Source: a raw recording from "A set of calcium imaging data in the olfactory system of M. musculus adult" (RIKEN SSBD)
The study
Two-photon GCaMP imaging of the adult mouse olfactory system (sensory neuron cell bodies, their axon terminals in glomeruli, and mitral/tufted cells), comparing activity during nasal airflow and during odors at several dilutions.

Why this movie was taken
It is one of many recordings in a collection, not chosen for what it shows, and may be uneventful. A living, tracheotomized mouse gets artificial sniffing (one cycle per 0.6 s, inferred) and 'Hex' (hexanoic acid or hexanal, 1:100, inferred from the label) for 12 s. Onset near 55 s is inferred, not recorded. GCaMP3 is in mitral/tufted cells, inferred to be dendrites in glomeruli. Both panels show the same 306 x 24 µm strip. Top: fluorescence in gray. Bottom: dF/F against the mean of 48-53 s; black no change, red to yellow to white increase, blue to cyan decrease. 288 frames, 0.097 s apart, each the mean of 3 scans, cover 48.0-75.9 s of an 81 s recording. The dF/F is blurred by 4 µm, detector offset is not subtracted, and motion and bleaching are not corrected.

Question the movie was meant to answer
Does fluorescence in this strip change around the odor period or with the sniff cycle, and if so where, when and in which direction?

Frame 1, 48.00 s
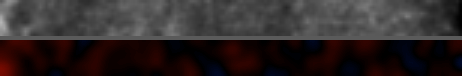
Mitral and tufted cells, the output neurons of the olfactory bulb, are at rest here, before the expected odor. Each typically sends a primary dendrite into one glomerulus, where it branches into a tuft and receives glutamate from axons of sensory neurons sharing one odorant receptor. In other work, excitation and spikes spreading into the tuft open voltage-gated calcium channels, which GCaMP3 reports as brightening, while periglomerular and other interneurons limit this drive and can suppress some glomeruli. Because the tracheotomy separates breathing from nasal airflow, artificial sniffing sets when air reaches the nose. Airflow alone can also activate some sensory neurons, so the trial can test sniff-locked activity as well as the response to 'Hex'.

The uneven resting fluorescence fits densely packed dendritic neuropil, with a brighter structure at one end and weakly labelled tissue at the other; glomerular borders are not clear. Calcium is close to baseline: dF/F shows only small, faint patches, more of them positive than negative, strongest beside the bright structure. This could reflect a sniff phase, spontaneous activity, photon noise or slight tissue movement at a steep brightness edge, and bleaching would favor positive values this early. One frame cannot separate these.

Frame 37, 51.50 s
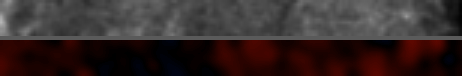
Mitral and tufted cells already follow the airflow before any odor. GCaMP3 in both bright neuropil regions rises and falls by about 5% either side of its mean every 0.60 s, the expected sniff cycle, and by about 13% in the narrow sliver at the extreme bright end. Each inflow of air probably drives some sensory neurons, as in other work where about half of the glomeruli respond to airflow on the sensory axon side and more on the mitral side (PMC13116878). The neuropil brightens nearly everywhere without shifting sideways, which argues against simple tissue sliding, though small focus changes remain possible. The region toward the weakly labelled end peaks about 0.04 s before the bright-end region.

The dim mid-strip neuropil between them also fires a brief, shared burst. At 50.24-50.33 s it rises almost 30% across roughly 45-60 µm, then returns to baseline by about 50.6 s, while its neighbors do not join. It may be one glomerulus, where the tufts of sister cells share input and excite one another. The burst falls near the usual sniff peak but is absent one sniff earlier and later, so it may be spontaneous or an occasional strong answer to airflow. No steady decline suggests bleaching.

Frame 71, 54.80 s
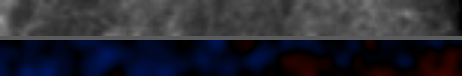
Mitral and tufted cells keep pulsing with the sniff right up to the expected onset, with no odor-like activation. GCaMP3 in the bright-end neuropil and in the neuropil toward the weakly labelled end still cycles by about 5% either side of its mean every 0.60 s, the latter slightly ahead, and the sliver at the extreme bright end cycles by about 12%. Airflow-driven sensory input renewed with each sniff fits this regularity; the dips near 54.2 s are troughs of the cycle.

Beneath the rhythm, the average over whole sniffs slides in the bright-end neuropil from about 4% above baseline near 52 s to about 6% below it near 54 s, then partly recovers. The other bright neuropil keeps a flat average, so bleaching of the whole strip is unlikely; a slow ebb in ongoing drive or a slight focus change could do it.

The mid-strip neuropil pulses weakly and irregularly. It lifts slightly near 51.5 s and again around 53.5 s, but the strong burst of 50.3 s does not recur.

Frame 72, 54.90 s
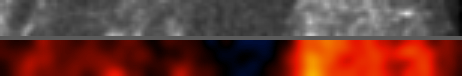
Mitral and tufted cells toward the weakly labelled end switch on abruptly, probably because the first sniff carrying odor has driven their sensory neurons to release glutamate. Across roughly 95 µm of neuropil, GCaMP3 goes from near baseline to about 60% above it within one 0.1 s frame, so calcium entered many tufts almost together. The timing fits the inferred onset near 55 s, and the rise is far larger than the airflow pulses of the preceding sniffs, though a single frame cannot exclude a spontaneous burst.

The rise stops sharply at the dim mid-strip neuropil, which stays slightly below baseline although it burst at 50.3 s. This strengthens the idea that the two zones belong to different glomeruli with separate inputs; the active zone could include more than one. The mid-strip lag may mean missing excitation or local inhibition.

The neuropil on the far side brightens weakly and in patches, perhaps from weaker input. Its fine structure also looks sharper, so a focus shift may contribute there, but hardly explains the strong, bounded rise.

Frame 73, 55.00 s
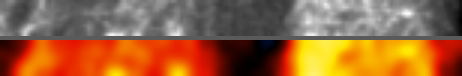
A second territory of mitral and tufted cells has now joined the response. Across roughly 130 µm on the bright-end side of the silent gap, GCaMP3 fluorescence climbs from weak and patchy to strongly raised in 0.1 s, while the first zone rises further. This favors calcium entry over the focus shift I raised for that side, so its earlier patches were probably the start of this rise.

The lag of about one frame fits glomeruli with different receptors, where weaker or slower sensory input recruits output cells later in the same sniff. Because GCaMP3 reports small calcium rises poorly, a weaker response could also merely cross detection later.

The mid-strip neuropil, about 40 µm wide, stays near baseline between the two active zones, so the drive is selective rather than a shift of the whole field. Its slight dip has faded instead of deepening, so this frame offers no support for active inhibition there; missing or later input is the simpler guess. Rises of about 75% and 120% in the two zones far exceed the earlier airflow pulses, which favors odor.

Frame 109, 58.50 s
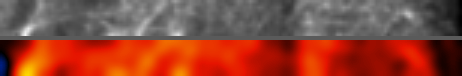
Mitral and tufted cells in both territories now pulse strongly with every sniff, because each odor-laden inhalation probably renews sensory glutamate release. GCaMP3 swings by about 20-25% either side of a raised mean, peaking every 0.6 s, with the first territory about 0.07 s ahead. The sniff peaks themselves then shrink. The first territory falls from 160% at 55.7 s to about 68% by 58 s, while the bright-end territory goes only from 163% at 55.8 s to 134% by 58.1 s. Receptor adaptation is a likely cause, since prolonged odor in other mice weakened glomerular responses at the sensory neurons (PMC4585128); growing inhibition could add to it.

The mid-strip neuropil does respond, correcting my guess of missing input. It rises to 56% later in the first sniff, by 55.3 s, then follows the sniffs about 0.1 s behind the bright-end territory, with peaks building to about 100% at 57.6 s. Slower input or recruitment among sister cells is plausible.

The sliver at the extreme bright end brightens smoothly to about 49% by 55.5 s, loses nearly all its sniff rhythm and slips below baseline by about 58 s. Odor-driven suppression of a neighboring glomerulus could do this; focus movement is less likely to erase a rhythm.

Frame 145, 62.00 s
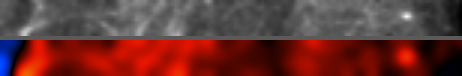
The mid-strip mitral and tufted cell neuropil drops to a weaker level of response within about one second, while its neighbors keep pulsing with each sniff. Its sniff peaks fall from 83% at 58.9 s to 53% at 59.3 s and 30% at 60.0 s, but it does not fall silent: small pulses of about 25-45% follow, again later in the sniff than the flanks. Loss of regenerative excitation among sister cells or rising inhibition could end the strong phase together; simple adaptation would be expected to act more gradually.

The two flanks now diverge differently. The bright-end territory weakens, its sniff peaks sliding from 103% to about 70%, as continued adaptation would predict. The first territory has stopped declining and holds peaks of about 63-75%, so bleaching of the whole strip is not the cause. At 62.00 s both are simply in a sniff trough.

The compact structure toward the weakly labelled end pulses in step with the territory around it, so it is probably a dendritic process with strong calcium signals, standing out as its surroundings fade.

The sliver at the extreme bright end sinks to about 30% below baseline with almost no sniff rhythm. In-plane drift of about 1 µm is too small to explain this, so suppressed activity there is more likely.

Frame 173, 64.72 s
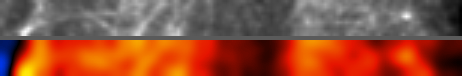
Mitral and tufted cells in the two flanking territories keep following each sniff, with the adaptation of the first seconds now levelled off. The bright-end territory peaks at 73-82% on every cycle and drops to about 35-45% between. The first territory peaks about 0.06 s earlier, dips to 43% on the sniffs near 62.8 and 63.5 s, then recovers to 58% at 64.72 s. Partial recovery while odor is still expected suggests a balance of adaptation, inhibition and renewed sensory input rather than a steady rundown or bleaching. Sideways tissue motion at the sniff rate is far too small to create these pulses.

The mid-strip neuropil flares on two consecutive sniffs, to 46% at about 62.4 s and 59% at 63.07 s, peaking about 0.1 s after the bright-end territory, then returns to weak pulses of about 20%. The flares ride on the sniff but are not given by every sniff, as if delayed input sometimes tips the sister cells into a larger shared burst.

The compact structure stays raised in the troughs and pulses with the first territory, so its calcium clears less completely than that of the surrounding neuropil. The sliver at the extreme bright end remains about 30% below baseline and nearly without rhythm, consistent with lasting suppression.

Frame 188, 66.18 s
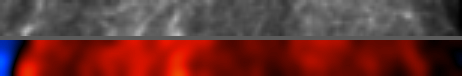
Mitral and tufted cells in the flanking territories keep cycling with the sniff, with a small constant offset. The first territory peaks at 64.72, 65.30 and 65.89 s and is already falling while the bright-end territory crests up to one frame later, an average lead of about 0.07 s that echoes the onset. Earlier sensory input or quicker inhibition could set this order. The peaks stay near 55-60% in the first territory and 70-82% in the other, so the response is holding rather than running down.

The mid-strip neuropil stays about 15% above baseline and shares the rhythm only weakly and late. Its pulses reach only about 20%, until a somewhat larger one of 34% at 66.08 s, after both flanks have begun to fall. Slower input, or release from inhibition as its neighbors quieten, could explain the delay.

At 66.18 s both flanks are dropping into an ordinary sniff trough, and the compact structure dims with them. No comparable sideways displacement of the tissue accompanies this dip, so clearing of calcium between sniffs is the simpler reading. Odor should last until about 67 s, so one low point does not show that the response has ended.

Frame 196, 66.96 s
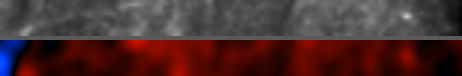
The flanking mitral and tufted cell territories complete one more sniff cycle here, so the drop at 66.18 s was not the end of the response. GCaMP3 is low at 66.28 s, reaches 51% in the first territory at 66.47 s and 55% in the bright-end territory at 66.47-66.57 s, then falls to about 16-21% by 66.86 s, below earlier troughs but still above baseline. Another inhalation probably renewed glutamate release, then calcium cleared. The pulse is smaller than the one before, perhaps because odor delivery is already failing, and the deeper trough fits that. Sideways tissue movement at the sniff rate is too small to steepen the fall noticeably.

The mid-strip neuropil again pulses late: it is still at 24% at 66.47 s, peaks at 41% at 66.66 s and is at 25% by 66.86 s, while its neighbors are well past their own peaks. This is a larger version of its usual delayed answer to the sniff, through slower input or release from inhibition.

The sliver at the extreme bright end stays 24-36% below baseline, so its suppression lasts as long as the odor pulses. Odor should end about now; the next sniff should show whether this low lasts.

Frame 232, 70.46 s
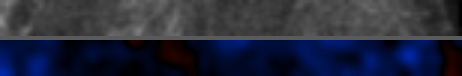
Odor drive to the mitral and tufted cells ends here: the strong sniff pulse due near 67.1 s does not come. The first territory slides from 17% to below baseline by 67.34 s, settles about 15% low by 68.1 s and almost stops pulsing, its sniff rhythm falling to under 1% either side of the mean against about 5% before odor. This is loss of airflow-driven activity as well as of odor response. Adapted sensory neurons that no longer answer airflow, reduced ongoing glutamate release or lasting inhibition could cause it; bleaching would not silence one territory alone.

The bright-end territory, by contrast, returns to baseline by about 68 s and keeps about two-thirds of its airflow rhythm. What lets go slowly there is mainly a thin strand, probably one dendrite and its branches, which stays about 16-23% raised until about 69 s and fades by 70 s. The compact structure in the first territory also outlasts its surroundings, until about 67.7 s. Both suggest that calcium or firing persists in a few processes after the shared drive stops.

The sliver at the extreme bright end regains its fluorescence and its full sniff rhythm within about 1.5 s of the last odor pulse. That paired recovery fits release from odor-driven suppression better than drift.

The mid-strip neuropil is quiet, slightly below baseline.

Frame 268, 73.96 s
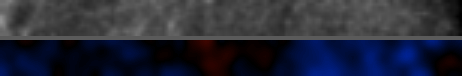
Mitral and tufted cells toward the weakly labelled end stay depressed after the odor. Their GCaMP3 sits about 13-14% below baseline, and their airflow rhythm is only about 1.5% either side of the mean, less than a third of its size before odor. The bright-end territory stays within about 4% of baseline and keeps pulsing at about two-thirds of its earlier size, and the sliver at the extreme bright end pulses fully. Bleaching or focus drift should not cut the rhythm of one territory and spare the others, so the first territory has probably lost ongoing drive. Sensory adaptation, which in other mice accounted for weaker glomerular responses after prolonged odor (PMC4585128), or lasting interneuron inhibition could each do this.

The mid-strip neuropil lies about 9% below baseline with weak pulses until a small shared burst at 73.66 s lifts it to about 8% above, across roughly 40-50 µm, fading by 74 s; the last frame catches its tail. It is weaker than the burst at 50.3 s but occupies much the same place, so this patch seems prone to fire together without odor. The depressed first territory does not join, and the bright-end territory hardly changes.

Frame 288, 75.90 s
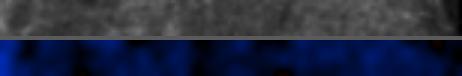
Airflow begins to move the first territory of mitral and tufted cells again. Its sniff rhythm, nearly absent after the odor, grows to about 4% either side of the mean, close to the 5% seen before odor, with crests near 74.25, 74.93 and 75.41 s. Its mean level is still about 10% below baseline but has risen slightly. Recovery of rhythm and level together fits returning sensory drive or fading inhibition, and is hard to explain by bleaching. There is no odor-like activation at any sniff phase, so odor probably drove most of the large response; airflow alone produces only these small pulses.

The bright-end territory keeps its rhythm of about 3.6%, and the sliver at the extreme bright end its larger one of about 13%. Both match the sniff period seen before odor, so airflow-driven input is the likeliest source, although small focus movement could add to it.

At 75.22 and 75.90 s nearly the whole strip is slightly low because these moments fall in sniff troughs, on top of a mean that is a few percent below the start in most places. Mild bleaching could contribute to that remainder. The mid-strip burst has faded and does not recur.

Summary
Mitral and tufted cells receive glutamate from odor-sensing axons in glomeruli; local interneurons limit that drive, and GCaMP3 reports the resulting calcium entry. Before odor, both bright territories already pulse with the 0.60 s sniff by about 5% either side of the mean, and the mid-strip fires one brief burst at about 50.3 s. At 54.90 s, neuropil toward the weakly labelled end switches on, the bright-end territory follows by 55.00 s and the mid-strip by 55.3 s. All then pulse with each sniff in that order. Sniff peaks shrink from about 160% to 68% in the first territory by 58 s, then mostly hold at 43-75%; the bright-end territory declines more slowly to about 70-80%. The mid-strip builds to about 100%, weakens after 58.9 s and flares again at 62.4 and 63.07 s. A narrow sliver at the extreme bright end instead sinks to about 30% below baseline and loses its rhythm. The last odor pulse comes at about 66.5 s. Afterward the first territory stays about 14% low and nearly stops following airflow until about 74 s, while the bright-end territory returns to baseline and keeps pulsing.

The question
Yes. Fluorescence rises strongly around the inferred odor period, from 54.90 s to about 67 s, in two territories flanking a mid-strip that responds later and less steadily. It follows the sniff cycle before, during and after odor: about 5% either side of the mean before, about 15-25% during odor in the flanks. Decreases also occur: the bright-end sliver during odor, and the first territory after it, where the airflow rhythm falls to under 1%. Three sister trials show the same pattern. In-plane movement at the sniff rate is under 0.1 µm and slow drift about 1 µm, too little to explain these changes, but focus movement is not fully excluded, sniff and odor times are inferred, and there is no blank-air trial.

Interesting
1. The territories keep a fixed order within the sniff. The first leads the bright-end territory by about 0.04 s before odor and 0.06-0.07 s at onset and during odor; the mid-strip trails the latter by about 0.1 s. Glomeruli may differ in sensory latency or inhibition. Confidence is high for the order, which recurs in the sister trials, and low for the cause. Recorded sniff timing and sensory axon imaging across dilutions would test it.

2. After odor the first territory loses its airflow response for several seconds while the bright-end territory keeps most of its own. Adapted sensory neurons that respond to both odor and airflow, or lasting inhibition, could explain this. Confidence is moderate to high for the effect. Imaging sensory axons in the same glomeruli, then local GABA receptor block, would separate these.

3. The bright-end sliver is suppressed during odor and regains its level and rhythm soon after. It may be the edge of a neighboring glomerulus that is inhibited or loses sensory input; in other work, suppression of mitral and tufted calcium was nearly always accompanied by reduced glutamate (PMC8059884). Confidence is moderate, because only about 6 µm is in view. A wider field, focus control and glutamate imaging would test it.

